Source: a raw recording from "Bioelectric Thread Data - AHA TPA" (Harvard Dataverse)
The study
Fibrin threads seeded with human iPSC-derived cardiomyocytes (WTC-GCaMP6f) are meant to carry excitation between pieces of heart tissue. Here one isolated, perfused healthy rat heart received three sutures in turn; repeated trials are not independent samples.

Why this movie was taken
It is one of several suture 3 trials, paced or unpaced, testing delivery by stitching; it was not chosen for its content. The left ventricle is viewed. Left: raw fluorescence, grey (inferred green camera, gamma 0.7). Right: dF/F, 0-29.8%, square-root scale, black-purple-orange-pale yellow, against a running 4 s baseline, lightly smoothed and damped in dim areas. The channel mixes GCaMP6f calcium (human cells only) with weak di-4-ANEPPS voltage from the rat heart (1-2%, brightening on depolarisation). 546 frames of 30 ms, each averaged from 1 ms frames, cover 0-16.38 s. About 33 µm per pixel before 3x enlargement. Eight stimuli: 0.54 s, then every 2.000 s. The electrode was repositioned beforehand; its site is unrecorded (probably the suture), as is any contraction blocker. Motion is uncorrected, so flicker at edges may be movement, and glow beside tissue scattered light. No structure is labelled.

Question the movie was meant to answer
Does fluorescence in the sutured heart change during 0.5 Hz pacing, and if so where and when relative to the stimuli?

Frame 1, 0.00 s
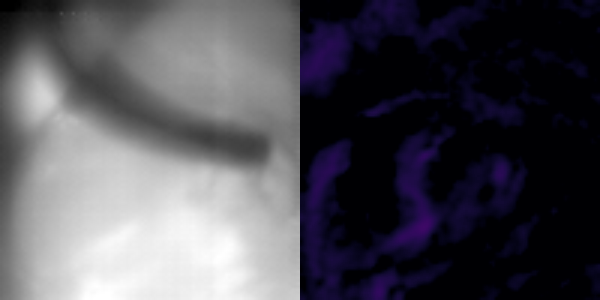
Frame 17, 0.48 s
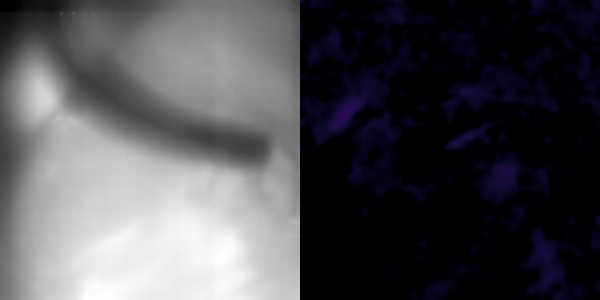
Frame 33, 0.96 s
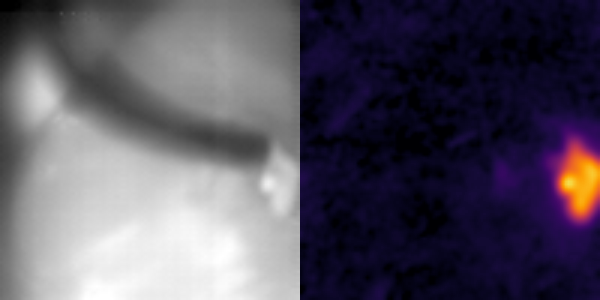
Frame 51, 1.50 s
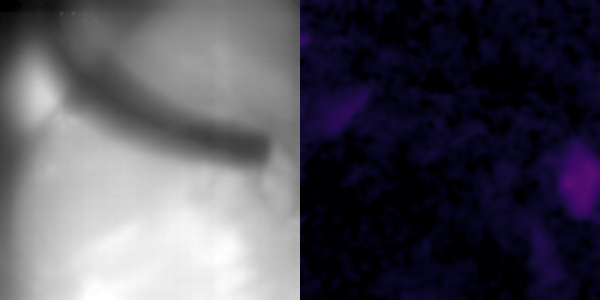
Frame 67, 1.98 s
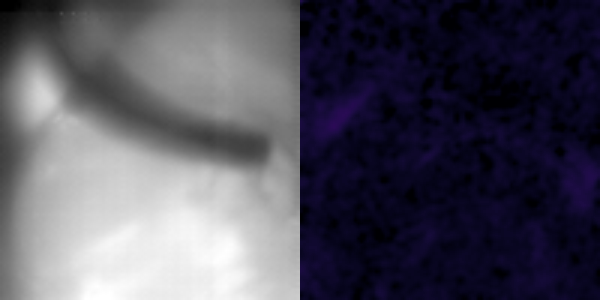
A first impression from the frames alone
About 48 host beats never fire a graft that responds to all eight stimuli. Seen: the graft gives one full transient per stimulus and none at other times. Rested intervals that contain host beats (before 0.54 s, 1.9-2.5 s, 6.0-6.5 s, 7.9-8.5 s, 12.0-12.5 s, 14.0-14.5 s) show no graft transient. Eight captures out of eight rule out dead or refractory cells as the reason. Inference: the host-to-graft connection is absent or too weak at this early time after stitching, through missing gap junctions, a fibrin gap, or host current too small for the graft load. A junction that is present but below threshold would look the same, because calcium reports only suprathreshold firing. One heart and one site.

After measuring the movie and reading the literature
Stitched-in human heart cells ignore the rat's heartbeat
A clump of human heart-muscle cells stitched onto one beating rat heart flashed with calcium after every electrical pulse in this recording but after none of the 32 heartbeats that could fairly test it, so in this recording the heart's own beat was not firing the clump.

What cannot be tested comes first. There is no unpaced recording of this clump that I can identify, no graft voltage, no staining, and part of the clump lies outside the view. The cause of what follows is therefore untested.

What is seen is clear. The rat ventricle beats about three times a second, as 0.7-1% brightenings over the whole tissue. A clump at the electrode tip brightens by about 50%, as GCaMP6f calcium should and the weak host dye cannot. In this movie it fires after 8 of 8 stimuli and at no other time.

The reader's 48 host beats are right, but only 32 are tests: the others fall too near a stimulus. None of the 32 is followed by a transient. The largest rise in any graft pixel is 1.11%, against at least 66.9% after a stimulus. Movie 021 adds 0 of 25, and 023 and 025 only 6 and 3, for 0 of 66, all from one heart. Six host beats nearly equal one pacing interval, so the graft might have been following every sixth beat; in 020 its delay is fixed to the stimulus (SD 2.5 ms) and not to the host (SD 122 ms). The other movies separate the two less well, because stimulus and host drift little against each other.

Some measurements point the other way. A bump of 0.36% in the graft does accompany host beats. It is simultaneous with, and weaker than, the ventricle's and has no local peak, so host light or motion explains it, but a subthreshold part is not excluded. In 023, latency falls slightly with host phase (p 0.02, 7 ms range), which 020 and 021 do not share. Averaging to 30 ms could hide such small shifts but not a transient.

The interpretation is partly supported. Shown: the graft was excitable and testable host beats did not fire it. Inferred: transmission was absent or below threshold. The clump may have had no contact at all, which the record's mention of shearing and a separate fragment firing once in 025 make plausible. Graft-to-host spread also seems absent, but that test is weak.

No source paper was found and the record does not discuss coupling to the rat heart. The nearest study opened, acute human implants in rabbit hearts, found entrainment periods in 12 of 69 traces and never 1:1 (PMC12477673). Human patches on rat hearts were uncoupled even at four weeks (PMC4498815). Absence here is thus expected. What remains new is a sutured thread, shown excitable by pacing.

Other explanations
1. The clump lies loose on or beside the heart with no tissue contact (sheared end). For: record names cell shearing; a second fragment fired once in 025, onset about 1.95 s, just after the 1.90 s stimulus and before the 2.10 s host beat, so cells are in pieces. Against: nothing decisive. A version of the best explanation; about 40% as the specific reason, a judgement.
2. Graft follows every sixth host beat. Rejected in 020 by latency; under 1%.
3. Coupled, but the 0.33 s host interval is too fast, so the graft is held partly depolarised or below threshold. For: 0.33 s is shorter than any interval tested; 025 misses 2 of 24 at 0.666 s. Against: a strongly driven graft should follow at 2:1-4:1, and it fires to every stimulus in 020 amid host beats. About 10%.
4. Host-driven transients too small to see. Against: at most 1.11% in any pixel versus 66.9% or more after stimuli. About 2%.
5. Host beats are only motion. Against: sharp positive 30-60 ms peaks across the ventricle. About 2%.

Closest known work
PMC12477673 (nearest; passages opened): small human iPSC-cardiomyocyte tissues under the epicardium of perfused rabbit hearts, followed up to 100 min. Same: acute, ex vivo, graft calcium against host beats; most traces not entrained; 12 of 69 had periods of entrainment, never 1:1, attributed to field effects; in its model a 100 µm gap abolished it. Differs: rabbit, pocket implant, spontaneously beating tissue, Cal520. Left as new: a sutured thread on rat, silent between stimuli and shown excitable by pacing, with no entrained beat in 66; one heart, short recordings, so it does not contradict 17%.
PMC4498815 (passages opened): GCaMP3 human ES-cell cardiomyocyte grafts on infarcted rat hearts, Langendorff imaging at 4 weeks. Same: calcium-reporter graft on rat heart; all 6 detected epicardial patches uncoupled. Differs: chronic, scar between, self-beating; intramyocardial grafts coupled up to 6.5 Hz.
PMC6004416 (search abstract only): fibrin microthreads with human cardiomyocytes in vitro.
PMC7523067 (search abstract only): dye mapping of human grafts in injured hearts.

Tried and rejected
Graft as a 6:1 follower of the host: rejected in 020. Host-locked bump as subthreshold coupling: no local enhancement, smaller than host, not fully excluded. Unpaced 018 as clean control: clump not identifiable. The 025 fragment flash as host-driven: follows the 1.90 s stimulus, precedes the 2.10 s host beat. An apparent 33% host-triggered rise in 025: transient already under way at the first frame. My earlier claim that isolation may be shown in both directions: withdrawn as too weak.

